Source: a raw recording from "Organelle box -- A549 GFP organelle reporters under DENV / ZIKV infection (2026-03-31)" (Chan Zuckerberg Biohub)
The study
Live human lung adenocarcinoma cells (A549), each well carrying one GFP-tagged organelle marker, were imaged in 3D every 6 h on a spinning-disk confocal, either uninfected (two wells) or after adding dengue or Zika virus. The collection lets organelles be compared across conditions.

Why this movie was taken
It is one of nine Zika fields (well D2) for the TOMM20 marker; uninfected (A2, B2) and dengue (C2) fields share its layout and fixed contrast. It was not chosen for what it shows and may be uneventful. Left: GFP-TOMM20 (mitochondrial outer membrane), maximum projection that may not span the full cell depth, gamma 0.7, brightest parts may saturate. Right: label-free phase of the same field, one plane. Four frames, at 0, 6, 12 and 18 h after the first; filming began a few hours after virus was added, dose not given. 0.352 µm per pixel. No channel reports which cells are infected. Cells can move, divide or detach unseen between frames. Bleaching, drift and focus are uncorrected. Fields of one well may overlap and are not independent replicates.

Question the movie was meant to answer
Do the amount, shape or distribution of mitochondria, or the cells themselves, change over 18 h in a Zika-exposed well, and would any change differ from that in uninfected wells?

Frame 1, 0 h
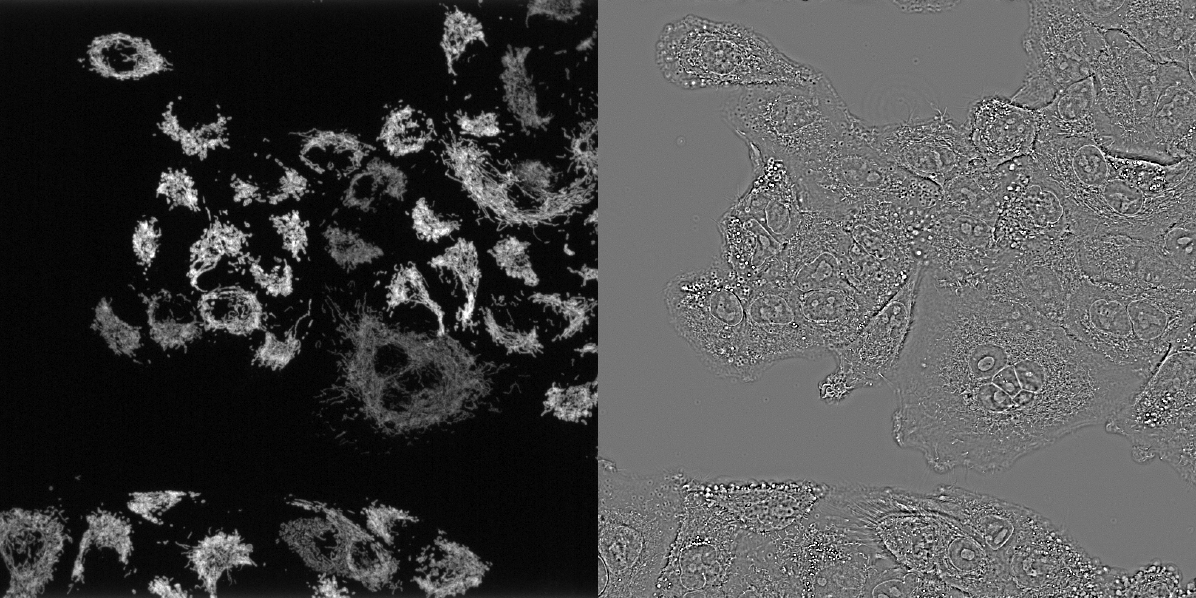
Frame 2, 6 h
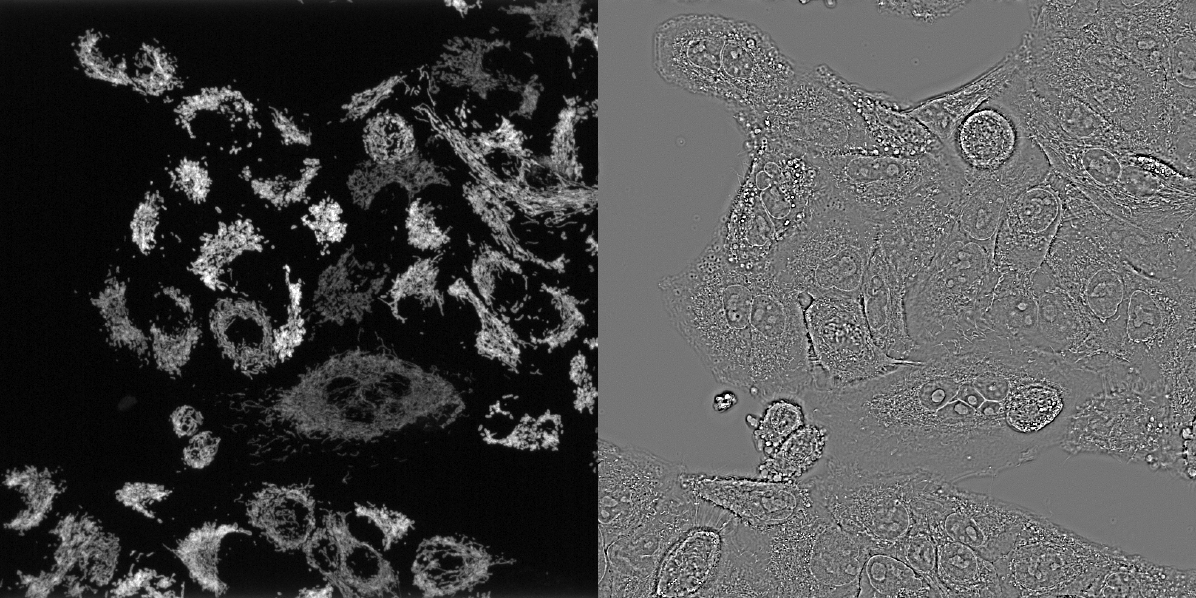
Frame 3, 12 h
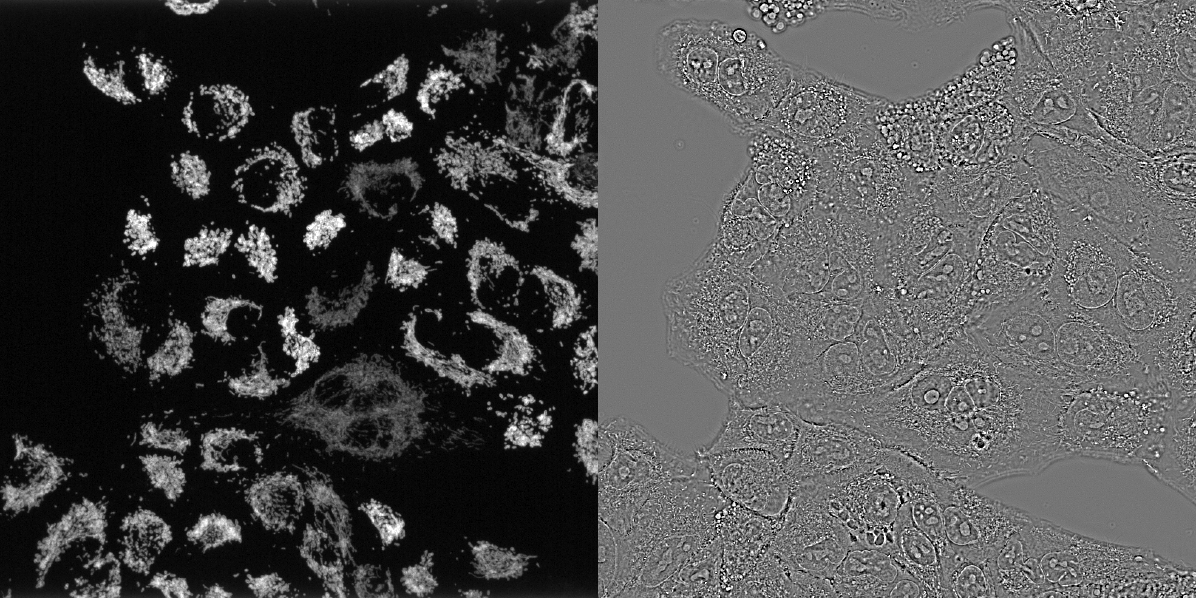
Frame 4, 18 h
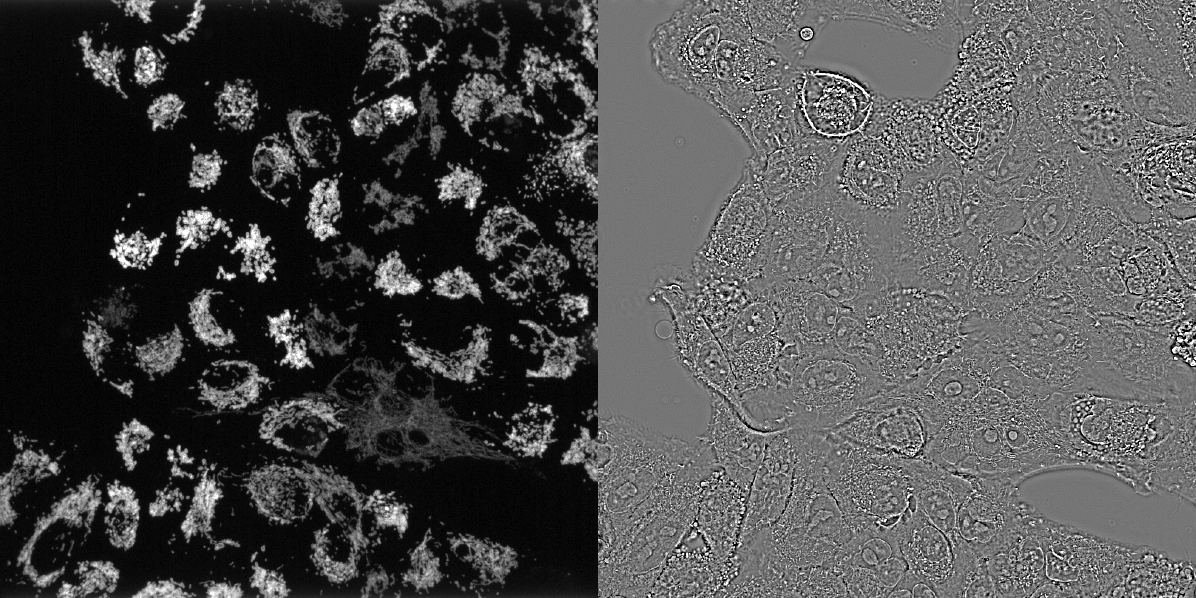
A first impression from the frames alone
Mitochondria break into separate clumps about 12 h before the same cell, or its successor, looks coarse and shrunken. Seen: at 6 h this cell holds its TOMM20 in coarse, separated blobs, while most neighbours still have continuous clumps or tubules and the cell itself is spread in phase. A cell with similarly scattered blobs occupies the site at 12 h, now as a granular patch. At 18 h it looks contracted, coarse and sharply bordered. Inference: network break-up may precede the granular state in individual cells, so the field's rise in free mitochondrial ends and its rise in granularity could be two stages of one process. The notes treat them as parallel trends. Identity across 6 h gaps is likely from position but not proven, and no marker shows infection.

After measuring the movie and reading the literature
Broken-up mitochondria do not clearly foretell coarse cells
One lung cell in a Zika-exposed well has scattered short mitochondria hours before it looks coarse, but only 4 of 12 strongly fragmented cells in three Zika fields turned coarse by the next frame, so the two changes are not shown to be stages of one process.

Mitochondria usually form tubules that fuse and divide; short, round pieces mean division or swelling prevails. The first reader proposed that one cell's mitochondria broke up about 12 h before the cell became coarse and shrunken, as two stages of one process.

The decisive tests (dense tracking, infection and death markers, the 3D stack) cannot be run on four projected frames. The runnable test did not support the claim clearly: of 12 strongly fragmented, not-yet-coarse clumps in three Zika fields, 4 were coarse at the next frame (1 of 4 in this movie), against 36 of 226 others.

Seen. The target's break-up is real. Local objects go 5, 12, 22, 19 and the largest connected share falls from 0.99 to about 0.7. It is the most blob-like of 69 clumps at 12 h, but only 14th of 64 at 6 h. Phase contrast rises from 33 at 6 h to 54 at 18 h, rank 8 of 75. Shrinkage is not confirmed: the mitochondrial footprint is 1988, 1698, 1873 px. The nearest 0 h cell, 18 µm away, is already granular; if it is the same cell, granularity came first.

Across cells. Pooled Zika links give a weak lagged correlation, r 0.14-0.28, robust to dropping the target. It does not differ significantly from uninfected fields (p 0.13-0.45), and dengue gives 0.18-0.23 at short link distances. In main the three intervals give -0.26, 0.19, 0.31. Tracing back from the coarsest 18 h cells, earlier fragmentation was higher in uninfected fields (medians 0.81, 0.80) than in Zika ones (0.58, 0.30, 0.62).

Population shift. Blobness rose 15-18 % in 3 of 3 Zika fields, 4 and 8 % in uninfected and 1 % in one dengue field. Clumps pooled at 18 h differ (0.127 versus 0.116, p 0.0002) and did not at 0 h. Yet one uninfected field ends at 0.127, above one Zika field at 0.123, and clumps and fields are not independent. With one Zika well and no infection marker, viral causation is untested.

Could processing produce it? A 1-px blur raises the metric as much as the trend, and projection can cut or merge networks. Sharpness is nearly flat and the giant neighbour stays tubular, so gross defocus is unlikely; depth effects remain possible.

Known. Zika-induced fragmentation before or independent of apoptosis is published in neural cells (PMC7785723) and TOM20-scored fragmentation in retinal epithelium (PMC7381349). Only the per-cell order against label-free coarseness would be new, and it is not established here. The record reports nothing on it.

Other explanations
1. True two-stage process (about 15 %). For: target order 6-18 h; weak pooled lag correlation. Against: 4/12 only (main 1/4); no significant difference from uninfected; main alone r 0.15, p 0.079 at 25 px; granular cell near the site at 0 h; no measured shrinkage.
2. Granularity first, or different cells at the site (about 12 %). For: granular 0 h cell and 18 µm jump. Against: stable position 6-18 h.
3. Optical or projection effect (about 8 % for the target; may contribute more to the field trend). A maximum projection can make separate-looking pieces from a network leaving the imaged depth, or merge pieces into blobs in a thicker cell; downsizing and gamma also alter small gaps. Blur mimics the metric. Against: dark gaps around fragments, flat sharpness, crisp neighbour.
4. Crowding or culture age for the field trend. For: mitochondria-covered area rises in uninfected fields too (0.177 to 0.265, 0.127 to 0.185) and blobness rises there by 4-8 %. Against: the crowded dengue field hardly changes.
5. Early death: untestable; the cell is attached with a visible nucleus at 18 h.

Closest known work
Nearest: PMC7785723 (passages opened). Zika gives fragmented mitochondria (short rods, swollen puncta) at 24 h in neural stem cells and SNB-19; ATP loss and caspase activation at 48 h; fragmentation persists under a caspase inhibitor, so it precedes or is independent of apoptosis. Same: fragmentation before decline, in populations. Different: fixed time points, neural cells, infection and death markers, no label-free phase. Left as new: only per-cell order against phase coarseness in A549, which this movie does not establish.
PMC7381349 (passages opened): TOM20 fragmentation at 48 h in Zika-infected retinal epithelial cells (about 54 % of cells); it also cites dengue blocking mitochondrial fusion in A549. Different: fixed, other cells.
PMC7349056 (passages opened): wild-type A549 confluency was unaffected over 6 days of low-dose Zika; apoptosis needed RIG-I loss to be marked. Warns against reading coarse as dying.
PMC10539660 (abstract only): Zika NS4A drives fission in trophoblasts.
PMC6851089 (abstract only): fragmentation follows BAX recruitment in apoptosis.

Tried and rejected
Global object counts and elongation: counts rise with cell number everywhere, not used. First Hessian script failed, rewritten. Raw lag asymmetry in main (0.30 versus 0.04) fell to 0.15, p 0.079, after ranking and controlling current phase (0.27, p 0.029 at 15 px). In Z5 and uB3 the reverse direction was as large or larger at 25 px (0.19 versus 0.09, 0.19 versus 0.12), and dengue's reverse at 15 px was 0.23, p 0.044. Main per transition: -0.26, 0.19, 0.31, so the first interval goes the other way. Quartile test in main: 3/10, 4/11, 5/12 versus 7/27, 7/31, 7/36. Trace-back medians at 12 h: Zika 0.58, 0.30, 0.62; uninfected 0.81, 0.80; dengue 0.23, so uninfected coarse cells were preceded by more fragmentation than Zika ones. Zika field Z2's 18 h median (0.123) is below uninfected uA5's (0.127); uB3 matched Zika at 12 h (0.122) before falling.

